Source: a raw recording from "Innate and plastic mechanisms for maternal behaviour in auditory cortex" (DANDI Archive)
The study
Mouse pups away from the nest emit ultrasonic distress calls, and virgin females can learn to retrieve them while co-housed with a mother and litter. The authors image calcium in excitatory or inhibitory neurons of female auditory cortex during tones, pup calls and calls morphed in tempo, to ask how much sensitivity to calls is innate and how experience and oxytocin shape it.

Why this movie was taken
It is one of many recordings made before and after co-housing, not chosen for what it shows. This is the baseline of a pup-naive virgin female (C57BL/6), later co-housed with playback of slowed calls. In vivo two-photon imaging of a calcium indicator (not named) in excitatory neurons; brighter means more calcium, which rises with firing. Morphed pup calls (changed interval between syllables) were played; the session name suggests call 71b, but sound times are not stored. One grey panel, about 3.9 frames/s, 0 to 58.62 s, cut from the middle of a longer recording (raw frames 1303-1536 of 2020). A 5-frame (1.3 s) running mean and spatial smoothing blur brief events; fine flicker is photon noise. Motion and bleaching are uncorrected; contrast is fixed; scale is unknown; the picture may be rotated or mirrored.

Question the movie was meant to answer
Do excitatory neurons in a naive female change brightness while morphed calls are played, and if so which cells, when, and separately or together? Without sound times, no change can be tied to a particular call.

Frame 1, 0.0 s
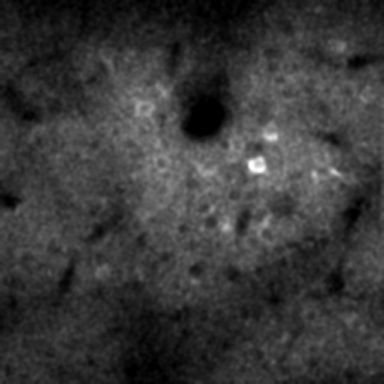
Excitatory neurons of the auditory cortex fill this plane, and the experiment asks whether pup calls at altered tempos drive them in a female with no pup experience. In such neurons, firing opens voltage-gated calcium channels. The indicator brightens within a fraction of a second and usually fades more slowly as calcium is pumped out, so it reports bursts better than single spikes. In other work, sound responses here are often sparse and vary from trial to trial, with inhibition limiting how many cells fire.

At this moment most of the population looks quiet: many cell bodies are faint rings or dark discs barely distinct from the neuropil, the mesh of dendrites and axons that glows diffusely between them. Rings are expected where indicator fills the cytoplasm but not the nucleus. One soma near the large unlabelled void, probably a blood vessel, is far brighter than the rest. A neighbour shows a bright crescent, and a short bright process farther away is probably a dendrite. The smaller dark streaks are probably capillaries.

A single frame cannot separate recent firing from strong indicator expression or high resting calcium. The bright soma still has a dimmer centre, which argues against a nucleus filled with indicator, as happens in overexpressing, unhealthy cells. Its rise or fall will be more telling.

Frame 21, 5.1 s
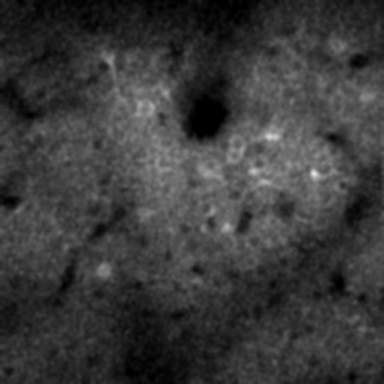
The brightest neuron was coming down from a burst of firing. Its soma loses nearly half its excess brightness within 0.5 s, is an ordinary faint ring by 1.8 s and is hard to pick out by 2.6 s, while its neighbours hold their brightness and shape. That fits calcium being pumped out and the indicator releasing it once spiking stopped, and it settles the earlier doubt: high expression or high resting calcium would not vanish so quickly. The burst began before or around the first frame, so its trigger is unknown.

A separate round soma, far from the first, brightens from about 3.3 s and has roughly doubled its contrast by 4.4 s before easing. The surrounding pattern of rings and capillaries stays the same, so a second, smaller transient is likelier than a focus change.

Two weaker rises follow. A spot and an arc directly against the faded soma peak together at 4.4 to 4.9 s, probably opposite rims of an adjoining neuron. Across the vessel a forked process with a thin shaft, probably a dendrite, brightens by 5.1 s. The tissue slips slightly sideways as this happens, but its depth looks unchanged, so brief firing is the better reading of both.

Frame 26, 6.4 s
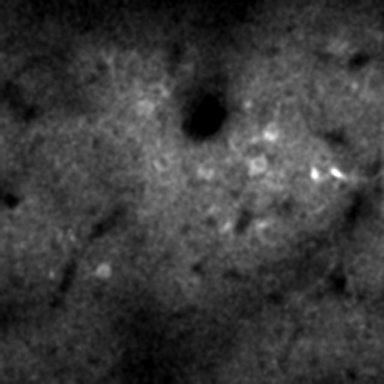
The brain begins to move, and several excitatory neurons brighten in the same second, so movement and firing have to be weighed together. The pattern of rings and capillaries across the plane starts to change from about 5.6 s, which firing cannot cause; the paired rings beside the vessel fade with it, and the forked process dims after 5.9 s.

The first neuron reappears. A ring with a dark centre forms in exactly its place from 5.4 s and brightens to 6.4 s as the centre partly fills. Renewed calcium entry would do this, but at this modest brightness a better-focused slice of the soma would too.

The strongest rise is in a short, slanted process, probably a dendrite, which is almost absent at 5.1 s and very bright by 6.4 s, alongside a brightening compact neighbour. Both come to far outshine the resting somata. That favours calcium entering active cells, though movement may have carried them into the plane. The distant round soma stays bright with little change.

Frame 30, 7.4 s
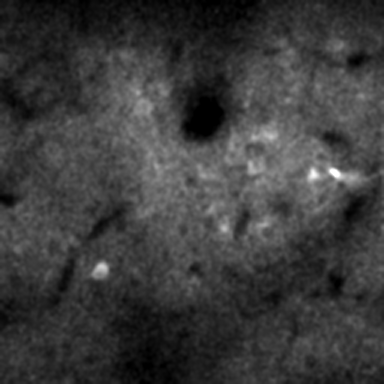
The brain is still displaced, and the bright cells now divide into those that fade with the movement and those that keep gaining signal. The first neuron loses its dark centre and part of its rim, while a dark disc with a faint rim, probably a weakly labelled or quiet soma, becomes clearer beside it. The rounded body near the vessel flattens and dims, and the paired rings blur away. These changes fit a plane sliding off those cells.

The slanted process stays very bright for the whole second, while a paler wedge at its far end brightens steadily, and its compact neighbour becomes triangular but keeps most of its signal. The wedge and process probably belong to one neuron, a soma with its dendrite. Sustained calcium in that cell would explain a rise this steady, though movement could still be revealing more of it.

The distant round soma gains about half again in contrast from 6.7 s while many other cells fade. It was already rising before the brain moved, so continued firing is its most likely cause, with a changed slice of the cell shaping its outline.

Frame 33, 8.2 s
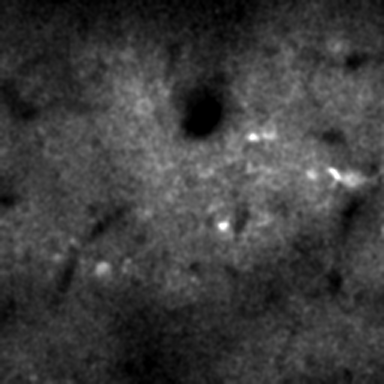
Two excitatory cells brighten together, the first good sign of shared timing in this population. One lies beside the vessel, next to the pale body there, and the other beside a probable capillary. Both are faint but already visible in those places, change little until 7.9 s, then jump by 8.2 s. They are smaller than most somata in the plane, so they may be the edges of cells or dendrites cut across.

Firing in both cells would explain a rise this abrupt at fixed positions. The plane had already been displaced for more than a second without lighting them up, which argues against movement alone. Movement remains part of the picture, because the dark disc and the first neuron fade over the same interval.

The wedge beyond the slanted process fills into a rounded body, and a faint branch leads from it. This is probably a soma with its dendrite, loaded with calcium as it brightens by more than a third, while the compact neighbour dims. The distant round soma dims by about a fifth as faint bodies emerge around it.

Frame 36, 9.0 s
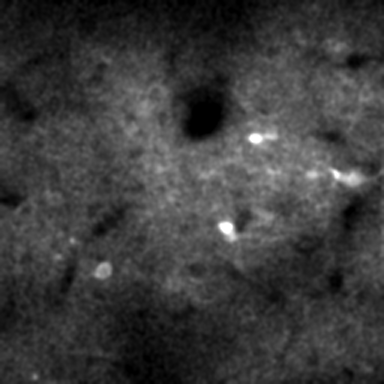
The two small bodies are probably neurons filling with calcium, and the brain's displacement reaches its greatest extent at the same time. The one beside the capillary widens most by 8.4 s and gains a tapered tail, with fine, faint processes leading away by 9.0 s, as expected of a soma giving off dendrites. The one beside the vessel swells into an oval while its pale neighbour narrows.

Resting dendrites can be too dim to separate from the neuropil. Calcium entering the soma and its dendrites would therefore make a tail and processes appear, and saturation would make a bright soma look larger. A change of plane would also do this, so the new outlines alone cannot decide between them.

Movement certainly contributes elsewhere: by 8.7 s a faint ring-shaped soma appears near the vessel as an older ring blurs into a patch, and the slanted process shortens while the body beyond it stays bright. The distant round soma has a crisp rim around a dimmer centre by 9.0 s, probably because the plane crosses its nucleus. Co-activation of the two neurons is likely but not yet separated from movement.

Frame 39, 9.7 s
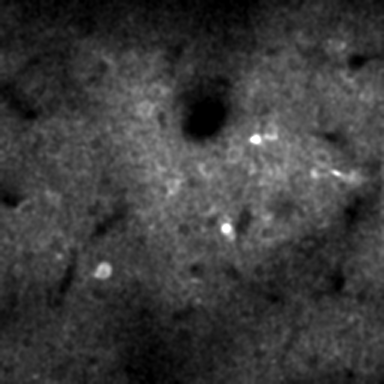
The brain moves most of the way back, and the brightest neurons stay bright through the return, which favours calcium over a lucky change of plane. From 9.2 to 9.5 s ring-shaped somata sharpen just below the vessel and beside the slanted process, as outlines would once the tissue slowed. The pale neighbour at the vessel gains a faint arch, so it is probably the brighter lower rim of a soma cut through its nucleus.

The bright body at the vessel shrinks only slightly although the rest of the plane has changed around it. The soma beside the capillary contracts to a round core as its tail dims and its fine processes disappear, and the body beyond the slanted process loses about 40% of its contrast. Calcium clearance would give that order, because thin dendrites empty faster than somata and a dimming saturated soma looks smaller, though focus change may sharpen the effect.

The distant round soma gains about a quarter in contrast. Several cells therefore remain active together during this movement, each with its own time course.

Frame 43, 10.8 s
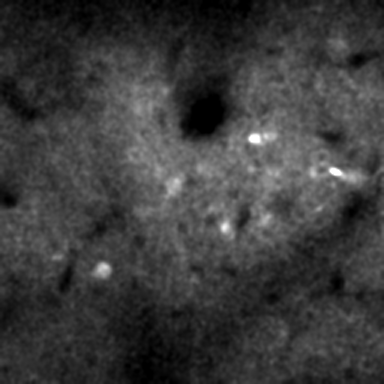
The brain shifts again while several excitatory neurons keep or gain signal, so movement and activity still overlap. The ring-shaped soma below the vessel dissolves into neuropil by 10.2 s, the pale neighbour loses its arch, and a thin oblique process, probably a dendrite, appears. A dark capillary profile far from these cells also changes shape. It contains no indicator, so these changes are movement.

The slanted process and the distant round soma jump together between 9.7 and 10.2 s. The process nearly doubles its contrast and stays high, while the round soma peaks at 10.0 s, its brightest so far, and eases. Firing in both cells at about the same time is a good explanation, although the shift could have added to it.

The soma beside the capillary keeps dimming, as expected if its calcium is being pumped out after the rise at 8.2 s. The bright body at the vessel hardly changes as the plane moves away from and back toward its starting depth, so prolonged firing or a large calcium load now explains it better than focus.

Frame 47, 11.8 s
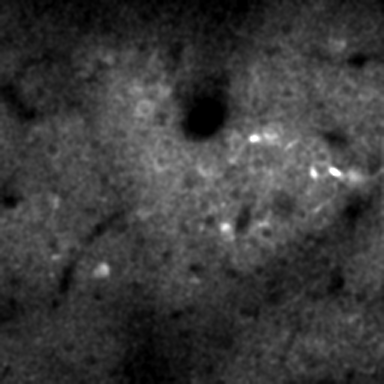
The brain moves back toward its starting depth while a small group of excitatory neurons stays bright. The pale neighbour at the vessel regains its arch, a ring-shaped soma across the vessel sharpens by 11.8 s, and a patchy body below the vessel has largely faded by 11.3 s. A distant dark capillary profile joins into a longer curve. It contains no indicator, so this return is movement.

The clearest brightening is in the compact neighbour of the slanted process, which jumps between 10.8 and 11.3 s and is very bright by 11.8 s. Much of its rise comes before the plane has recovered. Calcium entry during firing could explain it, but it rises while the tissue is moving, so focus may have helped.

The slanted process and the soma beside the capillary change little as the plane shifts around them, which suggests their signal is calcium rather than depth. The bright body at the vessel begins to shrink, and the distant round soma loses about a quarter of its contrast. These cells are no longer rising together but clearing at different times.

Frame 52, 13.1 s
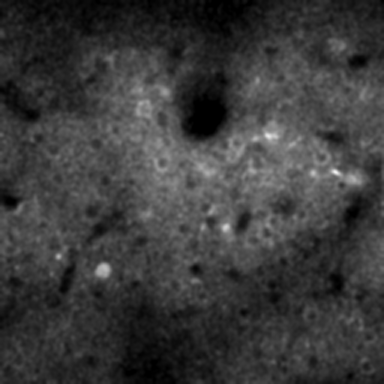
The brain has settled, and neurons that lit up during its movement are now clearing their calcium. Ring-shaped somata sharpen beside the slanted process and across the vessel, and from 12.3 s the pattern of cells and capillaries over the plane stays constant. The bright body at the vessel nevertheless goes on fading after that, losing more than half its remaining signal by 13.1 s. The slanted process and the soma beside the capillary also dim while the plane is steady. Loss of focus cannot explain a decline that outlasts the movement, but calcium extrusion can.

The compact neighbour falls more abruptly, mostly between 12.0 and 12.5 s as the tissue comes to rest, so a focus change may account for part of its drop. The body beyond the slanted process fades only a little, as expected if a soma clears calcium more slowly than its thin dendrite.

The distant round soma brightens slightly and holds, now with the plane steady, which makes firing a better explanation for its signal than movement. The movement itself may have come from the animal shifting posture, though that is a guess.

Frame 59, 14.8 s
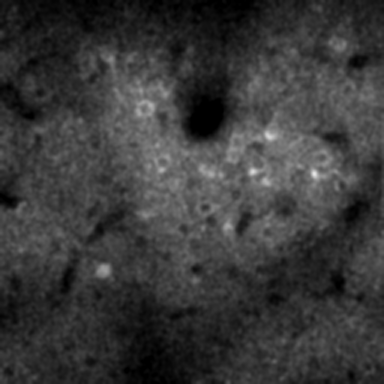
Calcium keeps clearing from the neurons that were active during the movement, and a different neuron begins to brighten. The plane stays steady through this interval, yet the slanted process falls to less than half its contrast by 14.1 s, and the body beyond it halves by 14.8 s. The distant round soma and the soma beside the capillary dim too. Declines this gradual, in separate cells and without a change in the surrounding rings, fit extrusion after firing.

The first neuron is inconspicuous, but a spot and an arc against its lower edge brighten together and peak near 14.6 s. They lie on opposite sides of a dark centre, so they are probably the rim of an adjoining neuron. They lit up in the same way near 4.5 s, which makes this a probable second transient in that cell.

The compact neighbour of the slanted process also rises modestly from 13.8 s, and the forked process across the vessel begins to do so. The pale neighbour at the vessel becomes rounder and shows a thin process above it, as expected of a pyramidal soma giving off its apical dendrite.

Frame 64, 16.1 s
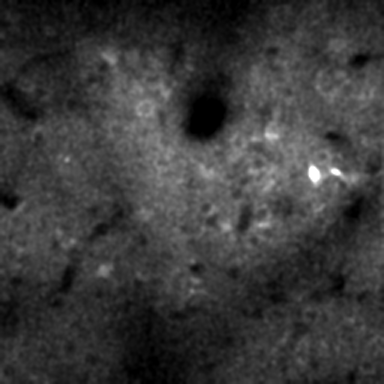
The compact neighbour of the slanted process fires, the clearest burst since the opening one. It barely changes until 15.1 s, jumps by 15.4 s and becomes the brightest structure in the plane, keeping its place. The slanted process brightens just afterwards, through 16.1 s, with the pale wedge at its far end. A burst in one neuron could load both soma and dendrite with calcium, and a faint bridge hints that they connect, but frame averaging blurs the true onset and order, so two cells firing close together is equally possible.

The tissue slips slightly sideways and the two spots below the first neuron fade into weak streaks. This shift is far smaller than the one during the earlier movement, and it cannot make a resting cell outshine every other soma.

The forked process across the vessel brightens in the same second, with its fork clearer than its shaft. The adjoining neuron below the first, bright at 14.6 s, is already clearing. The distant round soma dims, so this activity involves a few cells rather than the population.

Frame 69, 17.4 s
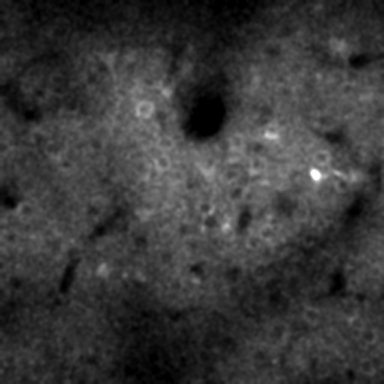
The compact neighbour and the slanted process are clearing calcium after their burst. The process falls to a third of its peak contrast between 16.4 and 17.4 s and is a faint streak at the end. The compact neighbour contracts more slowly to a round core and remains the brightest structure in the plane. In other neurons, thin dendrites clear calcium faster than somata because they have more membrane per volume, so this order fits one cell, or two connected compartments, recovering from firing. Saturation hides the first part of the body's decline.

The plane meanwhile comes back to rest, and the ring-shaped somata beside them and across the vessel sharpen slightly while the pale neighbour at the vessel loses its arch. A small focus change could speed the loss of the thin process, but the steady fading of the body is better explained by extrusion.

The body beyond the slanted process and the distant round soma also dim, continuing their slow decline. No population-wide burst is evident.

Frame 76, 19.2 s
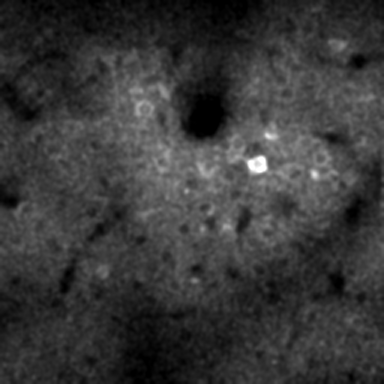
One excitatory neuron has fired a burst, the same cell that was bright at the opening. Its soma is barely distinguishable from neuropil at 17.9 s, is a faint ring by 18.4 s, and brightens steadily through 19.2 s to far outshine the population. From 18.4 s it keeps its place and outline while brightening, as expected if firing loads its cytoplasm with calcium. The centre stays dimmer, consistent with a nucleus poor in indicator. Frame averaging would turn an abrupt rise into this ramp.

The match in position and squarish outline makes a second burst in one cell far likelier than two cells. It must be quiet enough between bursts to sink into the neuropil.

The surrounding rings and capillaries change little, although the pale neighbour at the vessel regains its arch, so focus is at most a minor contributor. The compact neighbour was already dimming before this rise and continues to fade, and the distant round soma stays low, so the activity looks confined to one cell.

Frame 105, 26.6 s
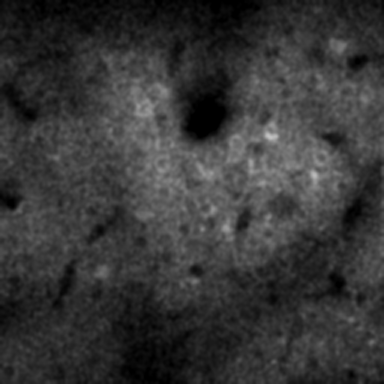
The neuron that fired at 19.2 s probably fires again before its calcium clears, and an adjoining neuron fires after it. The first soma dims by about 40% by 20.5 s, then by 21.8 s exceeds its earlier brightness and its dimmer centre nearly fills in, probably with signal from cytoplasm above and below the nucleus. It stays bright at 23.0 s, drops to a faint ring by 24.1 s and is hard to pick out by 26.6 s. Bursts separated by a pause, followed by calcium extrusion, would give this sequence. The pause is less certain, because the whole plane blurs slightly near 20.5 s.

As it fades, a spot and an arc on opposite sides of a dark centre brighten just below it. They rise from 24.1 s, peak together at 24.6 to 24.8 s and are gone by 26.4 s, while the surrounding cells hold still. This is the rim of a second neuron touching the first, and the cleanest of its three transients so far (near 4.5, 14.6 and 24.7 s). Neighbours this close can thus fire separately. The spacing is close to 10 s, but its link to any call remains unknown.

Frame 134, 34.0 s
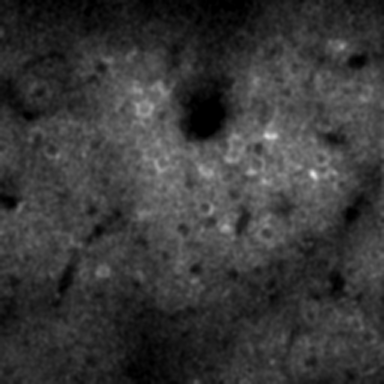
The neuron that fired at 19.2 and 21.8 s brightens weakly again. Its soma is hard to see at 26.6 s, is a clear ring from 27.1 to 28.2 s, and has gone by 28.7 s. The dim centre stays visible, so any calcium rise was small. Its loss within half a second is faster than after the earlier bursts, so a slight change of focus may have helped reveal and hide it. A ring-shaped soma beyond the capillary also becomes clear at about 28 s. This event is therefore a weaker candidate than the others.

The compact neighbour of the distant ring-shaped soma gives a more convincing transient. It rises from 32.0 s, nearly doubles its contrast to a peak at 33.3 s, and is declining by 34.0 s, while the slanted process beside it gains only slightly. The plane blurs a little between 32 and 33 s, but the cell remains bright after sharpness returns, which favours firing.

Nearby somata change less, and by 34.0 s the plane is steady. The two candidate events are seconds apart, giving no sign of shared firing between these cells.

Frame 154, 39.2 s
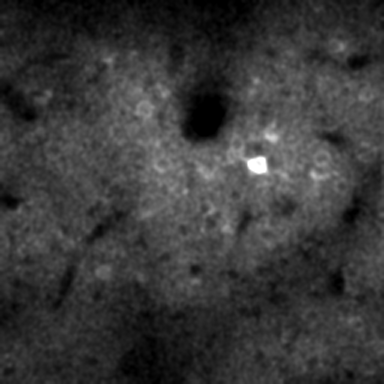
Three excitatory structures become active, two of them close together. The neuron touching the repeatedly active cell brightens first: its spot and arc rise from 34.8 s and peak near 35.6 s. A forked process on the far side of the vessel, probably a dendrite at a branch point, follows. It is absent at 34.8 s, bright by 35.8 s, brightest at 36.3 s and mostly faded by 37.4 s, the thin shaft going before the fork. Nearby ring-shaped somata look much alike before and after, which favours calcium entering and clearing over focus alone.

This is roughly 10 s after the adjoining neuron's last transient at 24.7 s. The overlap with the forked process suggests shared input or a direct connection, but neither is shown.

The repeatedly active neuron then fires a strong burst. Its soma is faint at 38.4 s but by 39.2 s far outshines the population, with its dim centre nearly filled and a short stub, probably a dendrite, visible. The plane blurs slightly then, but neighbouring somata change too little to explain this surge. It comes about 3 s after the other two, so these cells are not one synchronous group.

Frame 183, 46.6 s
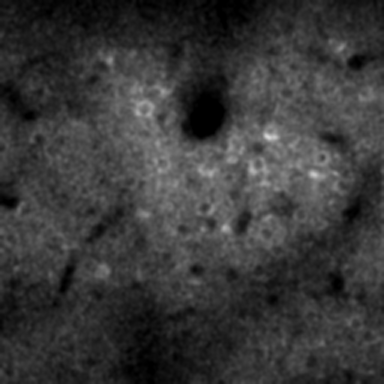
The repeatedly active neuron reaches the peak of its strong burst, then clears calcium more slowly than after earlier bursts. Its soma is fully bright at 40.4 s, when even the dim centre is lost, probably because the display saturates. The nuclear gap returns by 41.7 s, and the ring then holds with a slight rise until 44.8 s before fading to a faint ring by 46.6 s. That plateau suggests continued or renewed spiking rather than simple extrusion. Meanwhile the compact neighbour of the slanted process brightens briefly, peaking near 42.0 s.

The neuron directly against this soma then fires its strongest transient so far. Its crescent and the spot opposite it outline a second ring around a dark nucleus, peaking at 45.3 s. The forked process across the vessel peaks about half a second later, at 45.8 s, and both have largely faded by 46.6 s. The pair overlapped in the same order near 36 s, again roughly 10 s earlier, so this repeats rather than being a chance coincidence of focus. Nearby cells keep their pattern, so movement adds little. Most of the population shows no comparable surge.

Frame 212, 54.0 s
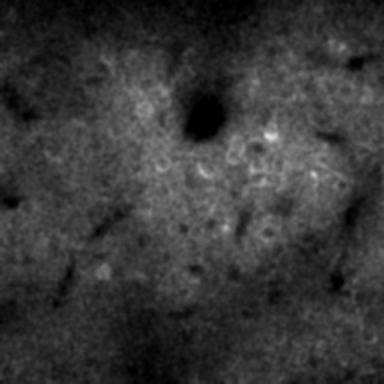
The repeatedly active neuron probably fires another short burst. Its soma goes from a faint ring at 46.6 s to a bright ring at 47.9 s, dims clearly by 49.1 s, is faint at 50.2 s and has merged with the neuropil by 51.5 s. Its dim nuclear centre stays visible and it fades sooner than after the 40.4 s burst, so the calcium load was probably smaller. Neighbouring somata hardly change during the rise, which favours firing over focus, and none visibly joins it.

Some later changes do look like small shifts in depth. By 54.0 s paired rings beside the vessel, a thin arc and a thin process meeting the compact body stand out, while the distant ring-shaped soma is lost and indicator-free capillary profiles lengthen. The pale soma at the vessel shows its arch from 51.5 s with a thin process above, probably a pyramidal cell with its apical dendrite.

The repeatedly active neuron itself is quiet at 54.0 s. The fragments there include the rim of the neuron touching it, which is only faintly visible, so they do not mean renewed firing.

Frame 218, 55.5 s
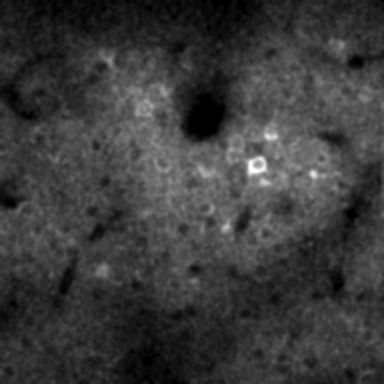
The repeatedly active neuron begins another burst, and the neuron touching it lights up at the same time. After a brief blur of the plane near 54.5 s, the rings and capillaries return to their usual pattern. The crescent of the adjoining neuron brightens from 54.3 s and peaks near 55.5 s. The first neuron's ring then keeps its place and outline, brightening slightly by 55.3 s and sharply by 55.5 s, while most neighbours hold or dim. Calcium entering the cytoplasm explains that better than focus. The nuclear centre stays dim, and frame averaging blurs the true onset.

The forked process across the vessel also starts to brighten by 55.5 s. Activity is therefore still sparse but not confined to one cell.

The adjoining neuron has now brightened near 4.5, 14.6, 24.7, 35.6, 45.3 and 55.5 s, intervals of about 10 to 11 s. Regularity like this would fit a response to a repeated sound or an internal rhythm. Sound times are missing, so a link to the calls is a guess. The first neuron's bursts have no such spacing.

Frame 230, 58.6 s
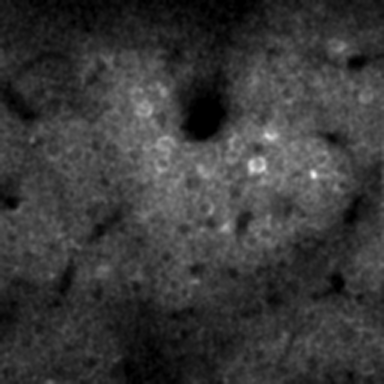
The repeatedly active neuron reaches the peak of its burst and then loses signal quickly. Its nuclear centre is nearly filled at 56.1 s, and the whole soma stays saturated from 56.6 to 57.6 s, as after the strong burst at 40.4 s. Several spikes or continued firing could load this much calcium, but saturation hides any structure within the plateau.

The forked process across the vessel is brightest near 56.1 s, again just after the neuron touching the active one peaked, and then fades. The crescent of that neighbour dims while the active neuron is still rising. Its transient is brief, and two cells in contact once more follow different time courses.

The active neuron's nuclear gap returns by 58.1 s and only a moderately bright ring remains at 58.6 s. Calcium extrusion probably drives this. A second ring-shaped soma emerges across the vessel and the vessel-side arch fades, so a small shift of the tissue may steepen the fall.

Most of the population shows no comparable change. This stretch therefore supports sparse activity in a few cells, without showing that calls drove it.

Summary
Auditory cortex excitatory neurons fire, calcium enters through voltage-gated channels and brightens the indicator, and extrusion then restores the dim state. Here a handful of cells do this in a mostly quiet population. One neuron dominates: bright at 0 s, firing again at 19.2-21.8 s, possibly weakly near 28 s, strongly at 39-41 s, briefly at 47.9 s and strongly from 55.5 s. Its dim nuclear centre reappears after each strong burst, which argues against unhealthy, indicator-filled cytoplasm.

A second neuron, touching it, brightens near 4.5, 14.6, 24.7, 35.6, 45.3 and 55.5 s. A forked process across the vessel follows most of these by about half a second. The compact neighbour of the slanted process fires at 15.4 s, and probably near 33.3 and 42.0 s.

The brain moves most at about 5.5-12 s. A distant round soma, the slanted process and the body beyond it, and cells beside the vessel and the capillary brighten during this period. Several go on fading after the plane is steady again at 12.3 s, so they were probably active, with movement altering their shapes. Later shifts are small.

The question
Partly answered. Several excitatory neurons in this naive female very probably change activity. The best evidence comes when the surrounding pattern is steady: the dominant neuron at 18.4-19.2 and 47.9 s, its adjoining neighbour at 24.7 and 45.3 s, and the slow decays after 12.3 s. Cells act partly separately, the two touching neurons usually at different times, and partly together: two bodies rise within the same quarter-second at 8.2 s, and the adjoining neuron and forked process repeatedly overlap. The movie cannot show whether calls or tempo drove any event, because sound times are missing. Small responses could be hidden by noise, averaging or movement.

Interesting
1. The adjoining neuron's six transients are 9.7 to 10.9 s apart, far more regular than the dominant neuron's. This could follow a repeated sound, an internal rhythm, or small sound-triggered movements, since the tissue slips slightly at some of them. I am fairly confident of the spacing, not of its cause. Sound times with silent trials would test it.

2. Brain movement and activity of several cells coincide at 5.5-12 s. Another baseline recording of this same field shows the round soma, slanted process and vessel body brightening together, and the round soma staying bright after the plane recovers. Locomotion and brief twitches are represented in auditory cortical excitatory neurons in other work [PMC10499203, PMC13326863], so a movement-related group is plausible. The animal's movement was not recorded here. Body and pupil video with a calcium-insensitive marker would separate state, sound and focus.

3. Few cells are active at any moment, as in awake rat auditory cortex, where fewer than 5% of neurons respond strongly to a sound at once [PMC2214813]. Two neurons in contact with different firing times suggest that inputs are sorted cell by cell. Recording spikes from both would test this.

